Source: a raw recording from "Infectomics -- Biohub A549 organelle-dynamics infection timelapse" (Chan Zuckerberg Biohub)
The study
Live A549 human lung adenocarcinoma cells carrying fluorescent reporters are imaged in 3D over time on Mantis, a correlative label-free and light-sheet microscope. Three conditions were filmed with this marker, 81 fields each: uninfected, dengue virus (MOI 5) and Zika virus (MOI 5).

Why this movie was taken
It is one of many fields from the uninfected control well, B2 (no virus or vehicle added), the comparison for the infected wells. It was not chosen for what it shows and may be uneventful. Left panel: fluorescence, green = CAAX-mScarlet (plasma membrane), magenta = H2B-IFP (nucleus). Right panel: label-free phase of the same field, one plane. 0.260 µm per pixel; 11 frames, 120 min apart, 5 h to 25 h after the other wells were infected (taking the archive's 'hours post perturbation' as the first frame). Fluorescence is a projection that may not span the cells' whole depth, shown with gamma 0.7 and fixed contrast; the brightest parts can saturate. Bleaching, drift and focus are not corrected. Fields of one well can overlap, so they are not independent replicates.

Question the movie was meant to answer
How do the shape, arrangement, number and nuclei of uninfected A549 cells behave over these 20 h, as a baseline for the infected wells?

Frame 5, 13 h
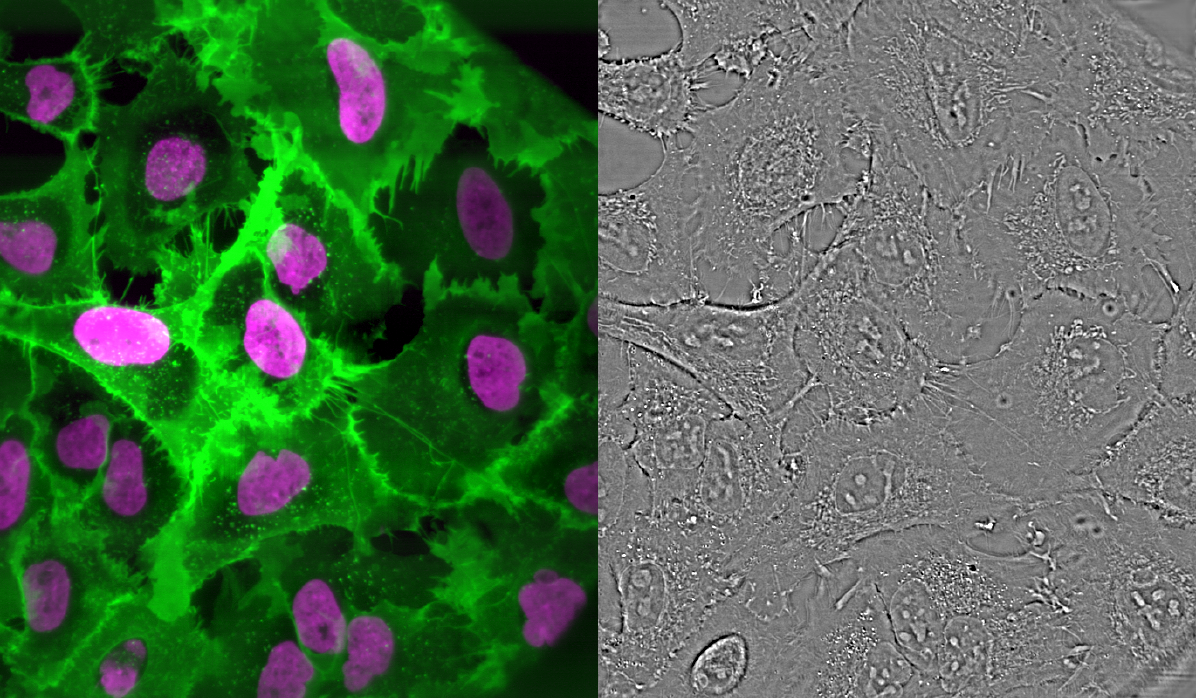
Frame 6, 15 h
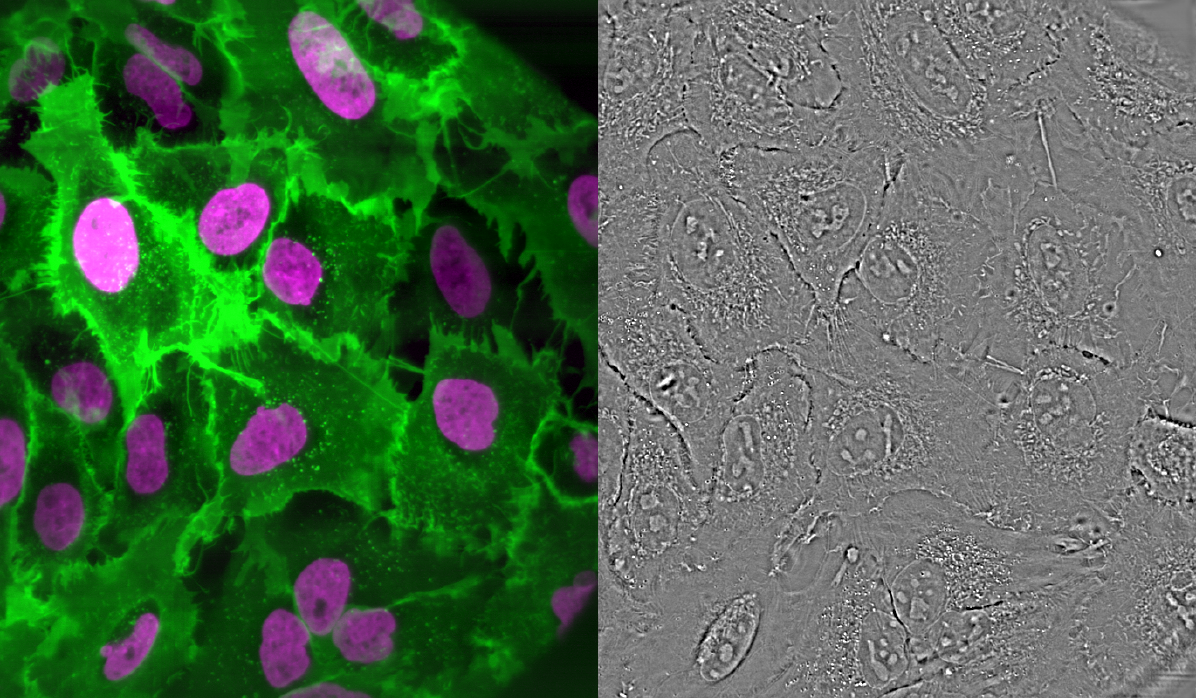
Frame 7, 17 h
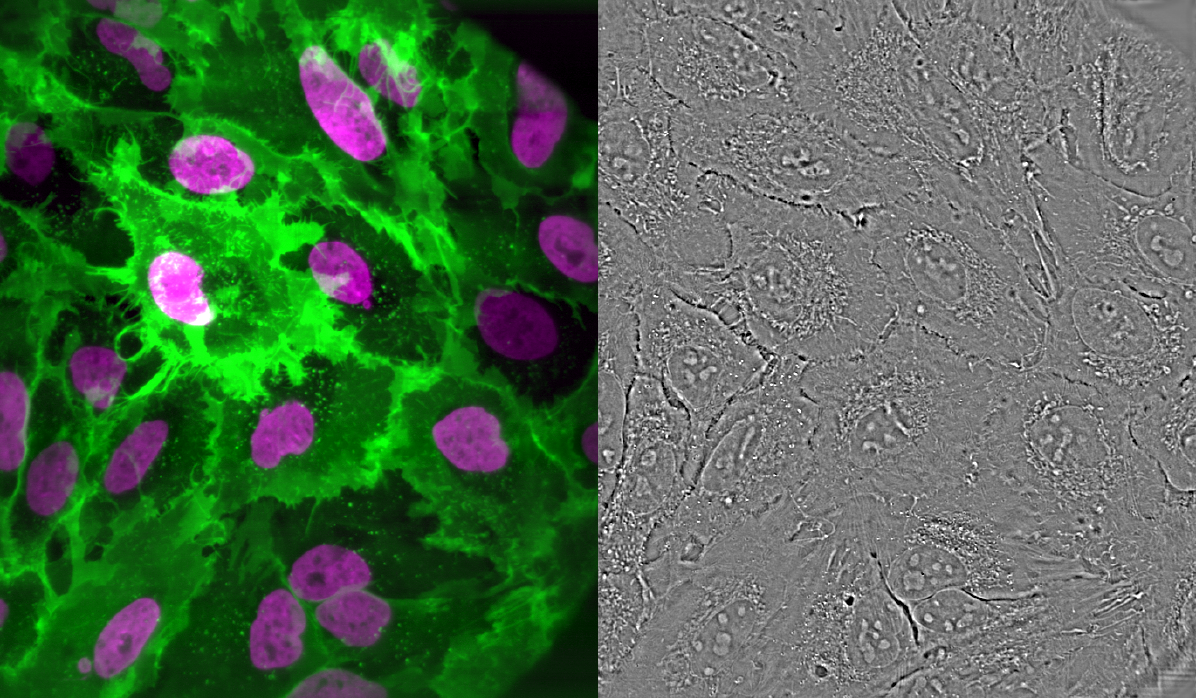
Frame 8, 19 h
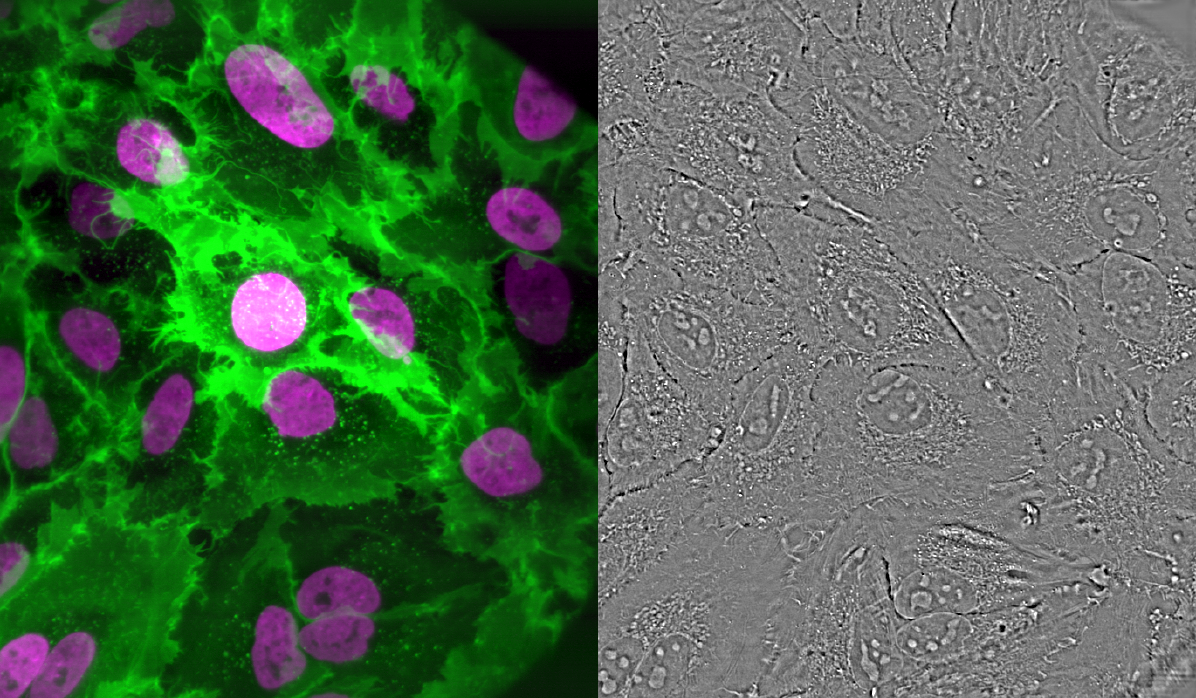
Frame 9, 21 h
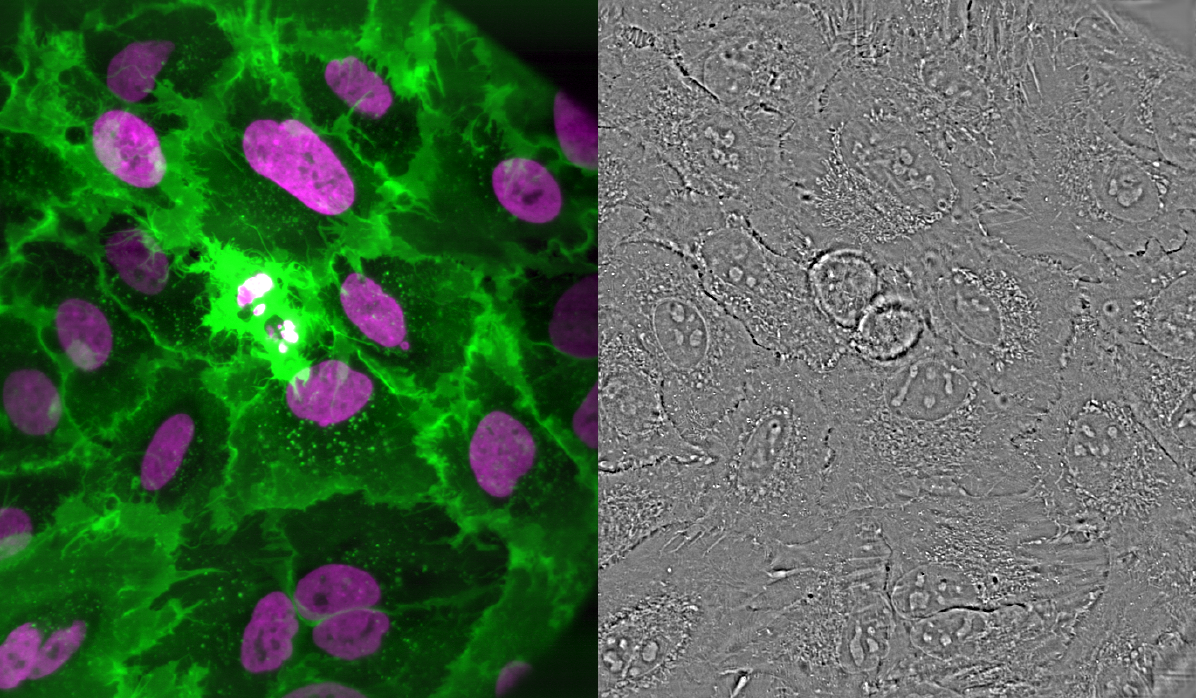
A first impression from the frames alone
Two non-mitotic cells form a sharp-edged, lens-shaped refractile body around a bent nucleus. Seen: in phase, the broad lower-left cell has a smooth, sharply bordered oval around its nucleus at 13 h and a longer one at 15 h. The H2B inside is dented or curved but not condensed into mitotic chromosomes. A comparable spindle-shaped outline surrounds the large upper nucleus at 23 h and especially 25 h, while that nucleus becomes waisted and then deeply notched. The notes treat the two cells separately and do not mention the second outline. Inference: both may show one reversible state in which lateral crowding or actomyosin contraction arches the cell body, thickens it around the nucleus and bends the nucleus. The first cell flattened by 17 h, its nucleus widened, and a small separate H2B body lay beside it, so such an episode might lead to budding. Alternatives: the first oval is a late-respreading daughter lying over a flat neighbour, and the second is only a phase edge of a thick nucleus.

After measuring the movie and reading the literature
Flat cells briefly squeeze and bend their nucleus
In two uninfected lung cancer cells, the nucleus and nearby granules sat in a sharp-edged oval with the nucleus dented, and both later spread out again without dividing; the cause, and whether the cells became thicker, could not be tested.

What could not be tested comes first. There is no z-stack, so local thickening is not shown, and no cytoskeletal label or inhibitor, so the cause is unknown. The general link between rim and bending was tested and came out against it.

In this uninfected field a broad flat cell at lower left has a sharp-edged oval around its nucleus at 13 and 15 h and none at 17 h. It shows in two channels: a smooth phase rim and a crisp dark oval in the membrane label. The oval also encloses a granular pocket, and the nucleus is dented on that side. Chromatin is not condensed. When the rim goes, the nucleus expands from 161 to 261 µm² and the rim score drops from the 98th to the 6th percentile.

The upper cell is weaker. Its nucleus shrinks and becomes notched, 462 to 264 µm² from 21 to 25 h, and the outline crosses the notch. But the rim is modest, there is no crisp membrane oval, the pocket texture is no higher than the nucleus, and the film ends before recovery. So 1 of the 2 named cells is confirmed.

The best case is in another uninfected field, B2_001007: one cell, followed through 11 frames without dividing, goes from 355 µm² at 15 h to a rimmed crescent of 139-180 µm² at 17-21 h and back to about 255 µm². It is 1 of 77 tracked objects and 1 of 5 other movies.

Parts of the first interpretation fail. Crowding is unlikely in such broad cells. Rim and bending are not coupled: bent nuclei are 5 of 28 high-rim objects and 97 of 687 others, and only 4 of 28 sharp area drops ended with a high rim. The score also catches cell edges, so this denies a rule rather than a rare joint state. Budding is open, because the small H2B body cannot be dated.

The projection may exaggerate the notch or area loss if the nucleus leaves the slab; it cannot create the separate phase rim. A daughter cell is unlikely. Three more uninfected fields and one dengue field gave no full case, and infection cannot be compared.

The record has no paper. The nearest opened paper, PMC6590062, shows transient vimentin rings denting nuclei in early spreading or after division. What is left as new is the oval with its pocket in already spread cells, in two cells. I judge this a new example of a known kind of nuclear deformation; the archive's 3D phase volumes would settle height.

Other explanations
1. Re-spreading daughter on a flat neighbour: about 5%. The mitotic cell at 11 h (about 100,505) has two new nuclei near it at 13 h, away from the oval; the broad cell shows no other nucleus and keeps this one at 17 h. The B2_001007 cell does not divide. Doubt: the lower nucleus is cut by the frame at 11 h.
2. Upper outline is only the edge of a thick nucleus: about 50% for that cell. For: modest rim, no crisp CAAX oval, pocket texture no different from the nucleus. Against: the outline bridges the notch.
3. Rim and bending are unrelated: true of the population. Low solidity (<0.93) in 5 of 28 high-rim objects versus 97 of 687 others; change in solidity versus rim rho -0.06, p 0.23, 386 links. Change in area versus rim rho -0.28 (links not independent). Of 28 links where area fell by over 35%, 4 ended with a rim above 95 (26 of 530 links overall); of 6 dip-and-recover tracks only 2 did, one of them a clipped object at a free cell edge in B2_000002. The score also catches free edges and merged nuclei lower solidity, so this excludes 'always' but not a rare joint state. Visible dissociations: a one-sided rim on a mildly waisted nucleus in B2_001007 and un-notched rimmed ovals in B2_008000.
4. Projection, light-sheet shadow or focus: about 10% for the whole event. The projection may miss part of the depth, so an apparent notch or area loss could be nucleus leaving the slab, and soft notch edges fit this. It cannot make the phase rim, which is a separate single plane and changes with the nucleus. Notches point in different directions in B2_001007.
5. Cell-in-cell or vacuole: about 5%. One nucleus, granular pocket.

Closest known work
Nearest: PMC6590062 (opened in part). Vimentin rings and juxtanuclear knots deform nuclei during early adhesion, and sometimes in re-spreading daughters, of RPE1 and HFF cells; rings are transient and nuclei recover. Same: reversible indentation beside a juxtanuclear structure in culture. Differs: mainly the first hours of spreading or after division, with vimentin labelled; no refractile oval or organelle pocket in the passages read. Left as new: the sharp phase and CAAX oval around nucleus plus pocket, in a cell already spread for 10 h of film, in 2 cells.
PMC10576810 (opened in part): actin-cap collapse into patches with taller, spherical nuclei in MET-active LoVo/GTL16 cells. Differs: oncogene-driven, patches stable, no reversible notch in the passages read.
PMC9443471 (opened in part): nuclear caging and invagination on suspended fibres. Differs: the fibres impose the shape.
PMC5974301 (abstract only): STEF depletion reduces apical actin cables and increases nuclear height.

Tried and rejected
Summed H2B as a proxy for height: rejected, because it falls with area in all listed shrinking nuclei. Solidity as a partner of the rim across cells: no association. Dip-and-recover search over 77 tracks: 6 dips, 2 with a high rim, 1 genuine. Automated rim score as a detector: it finds the known cases (main 15 h; B2_001007 17-21 h), but most other high scores are free edges, neighbour borders or one persistent ridge, so no prevalence is claimed. Segmentation dropped the 13 h oval at the frame border; judged by eye and CAAX measurement. Budding: not testable with 2 h sampling and one body.

